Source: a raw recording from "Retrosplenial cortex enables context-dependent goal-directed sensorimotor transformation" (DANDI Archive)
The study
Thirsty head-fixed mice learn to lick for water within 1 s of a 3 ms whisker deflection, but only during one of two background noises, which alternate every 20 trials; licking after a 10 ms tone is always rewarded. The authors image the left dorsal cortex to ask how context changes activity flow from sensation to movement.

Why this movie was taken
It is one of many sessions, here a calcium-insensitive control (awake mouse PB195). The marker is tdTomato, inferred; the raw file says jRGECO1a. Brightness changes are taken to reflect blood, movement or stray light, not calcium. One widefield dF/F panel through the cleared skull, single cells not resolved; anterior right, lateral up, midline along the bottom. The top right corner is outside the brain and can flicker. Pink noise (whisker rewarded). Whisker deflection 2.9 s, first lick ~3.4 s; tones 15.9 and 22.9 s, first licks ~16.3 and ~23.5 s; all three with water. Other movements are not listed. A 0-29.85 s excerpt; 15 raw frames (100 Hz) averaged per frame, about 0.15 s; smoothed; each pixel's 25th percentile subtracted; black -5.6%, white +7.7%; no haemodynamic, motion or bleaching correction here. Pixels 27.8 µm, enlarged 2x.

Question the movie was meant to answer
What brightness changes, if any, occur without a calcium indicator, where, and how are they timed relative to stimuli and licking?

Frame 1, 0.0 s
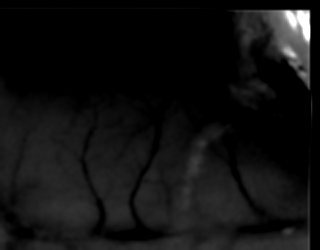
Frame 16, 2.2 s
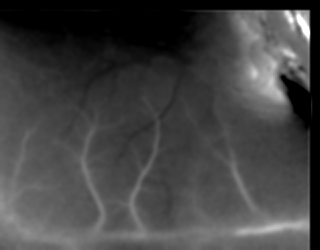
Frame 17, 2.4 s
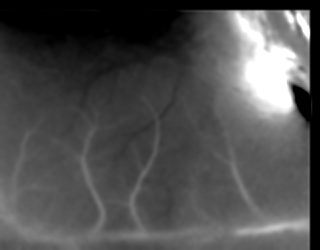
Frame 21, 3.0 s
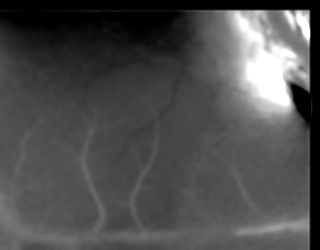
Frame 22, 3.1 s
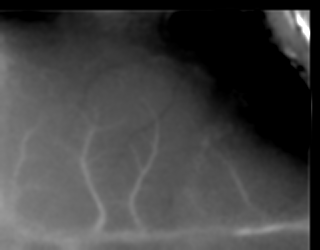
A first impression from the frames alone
Slow see-saw between a presumed artery and the draining veins in a calcium-insensitive signal. Frames: the curved vessel is bright with dark veins at 0.0 s, carries a fine bright trace at 8.4 and about 14.4 s when veins are dark or weak, and is dark with bright veins at 5.1-5.8, 15.9, 23.9, 26.4-27.2 and 29.9 s. The opposition fails at times, for example near 18.8-19.5 and 28.1 s, when the vessel is dark and some veins are also dark. Knowledge: extra haemoglobin absorbs light, whereas replacing deoxy- with oxyhaemoglobin brightens red emission. Inference: vasomotion or arousal drives dilation and then venous washout; the exceptions may be transit delays. It matters because this pattern would contaminate red indicator recordings.

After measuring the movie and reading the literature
Supposed artery-vein see-saw is a weakly responding band
In three recordings of one mouse, a curved line that seems to darken when the brain's veins brighten really brightens and dims along with its surroundings, only 15 to 24% less, so it need not be an artery working against the veins and may be a seam in the skull.

Some tests could not be run. No vessel diameter, reflectance, bright-field or raw baseline image is supplied, and images were not registered for motion. So the band's identity and the cause of the brightness changes remain untested.

What is seen is red fluorescence, insensitive to calcium, in which a curved anteromedial line alternates with the veins. The alternation is real as local contrast: 92 of the 121 frames with clear contrast are opposed, with r = -0.80 after 5.1 s but -0.39 over the clip. It fails near 1.5-3.3, 18.9 and 28.2 s.

It is not a see-saw in actual dF/F. Across three movies of mouse PB195, line and veins have opposite signs in 3 of 409 frames, and the line shares the sign of its own flanks in 469 of 469. The line changes 15-24% less than the cortex beside it. In the main movie one fixed slope predicts held-out stretches in 5 of 5 blocks; across the three movies it does so in 14 of 15, failing in one. Lag is zero and slopes are similar for fast and slow changes. A weak responder looks dark whenever its surroundings brighten.

The veins are only half explained. They tend to change more than the cortex, but a fixed gain fails on held-out blocks (0 of 5 predicted in the main movie), so they have dynamics of their own. After removing background, the line-vein relation is -0.56 here, which favours the first reader, but +0.64 and +0.13 in the same mouse's other two movies. That does not support a consistent artery-to-vein sequence.

The line may be the coronal suture: about 300 µm wide, granular, and running forward from near the estimated bregma. Against this, it was absent in 2 of 2 other testable mice and weakens towards the midline. Differences in clearing might explain that, but this is conjecture. An artery with steady oxygenation is the main passive rival, at about 20%. I claim nothing beyond PB195.

Could processing produce it? Subtracting a 25th percentile adds a constant per pixel: it can shift which frames look bright or dark, but not the slopes or correlations. Dividing by a session-wide F0 sets fractional gain, so steady non-cortical light there could create the weak response directly. Averaging 15 frames hides anything faster than 0.15 s, including heartbeat. The 30 s excerpt contains few slow cycles, so correlations rest on few independent events.

The nearest paper opened, PMC12119086, already describes blood-related contamination. The source does not discuss vessels or sutures in the passages read. What remains is a caution about reading local contrast as vessel behaviour.

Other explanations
1. Dilating artery followed by venous washout, 6%. For: opposed contrast; whole-clip partial r -0.56 after removing background in the main movie; veins have independent dynamics. Against: that partial r is +0.64 and +0.13 in the other 2 PB195 movies, and -0.84, -0.04, +0.59 across epochs here; no lag after 5.1 s; same-sign absolute change. Diameter untested.
2. Artery of steady oxygenation acting as a passive weak responder, 20% (part of the 0.88). For: fractional change ordered band < cortex < vein; absence in 2 other mice fits an individual vessel better than a suture. Against: similar gain for fast steps, ~300 µm width, granular edge, no equally low-gain arterial tree seen. Reflectance would decide; not available.
3. Motion or focus, 6%. For: the band profile shifts about 4 px between 0 and 29.9 s, and fast background steps may themselves be movement or stray light. Against: mean vein centroids moved 0.1-0.3 px early to late, sd 0.4-1.0; V3's 6 px range was not explained. No image registration was run, so refocusing remains untested.
4. Clipping, bleaching or repeats, <2%: central clipping 0.05% high and 0.6% low; reversals recur.

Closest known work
Nearest opened: PMC12119086 (passages). Same: activity-independent fluorescence in behaving mice changes with blood volume, vessel dilation and oxygenation, and widefield contamination is stated to be well documented. Differs: GFP, mainly two-photon; no weakly responding band or artery-vein opposition in the passages read. What is left as new: only the caution that a passive weak responder can mimic an opposing vessel, from one mouse.
PMC13012183 (opened, passages): skull clearing for awake widefield imaging; mentions sutures for glue application, but no suture effect on dF/F in passages read.
PMC13313688 (source, opened, passages): tdTomato controls, as above.
PMC12361817 (not opened, abstract): vasomotion measured by speckle; the phenomenon proposed, by a direct method.
PMC11177117 (not opened, abstract): combined fluorescence and reflectance; the control needed here.

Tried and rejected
SVD of high-pass frames: dominated by corner flicker, then veins. Lag search: best at zero after 5.1 s; the whole-clip minimum at -3.3 s (r -0.46) may reflect the opening transient. My first claim that veins have a fixed gain of about 1.33 was withdrawn: held-out R2 is negative in 5 of 5 blocks in the main movie and 3 of 5 in the third PB195 movie. Shifted-path nulls: 0 of 107 and 0 of 83 as low as -0.2 and -0.15 in the main and third movies; in the second, the lowest of 83 was -0.17 against the band's -0.21. Searching for the band in PB197 and PB186 failed; other oblique low-gain lines appear there. PB196 unusable. Two suture searches found no direct match.

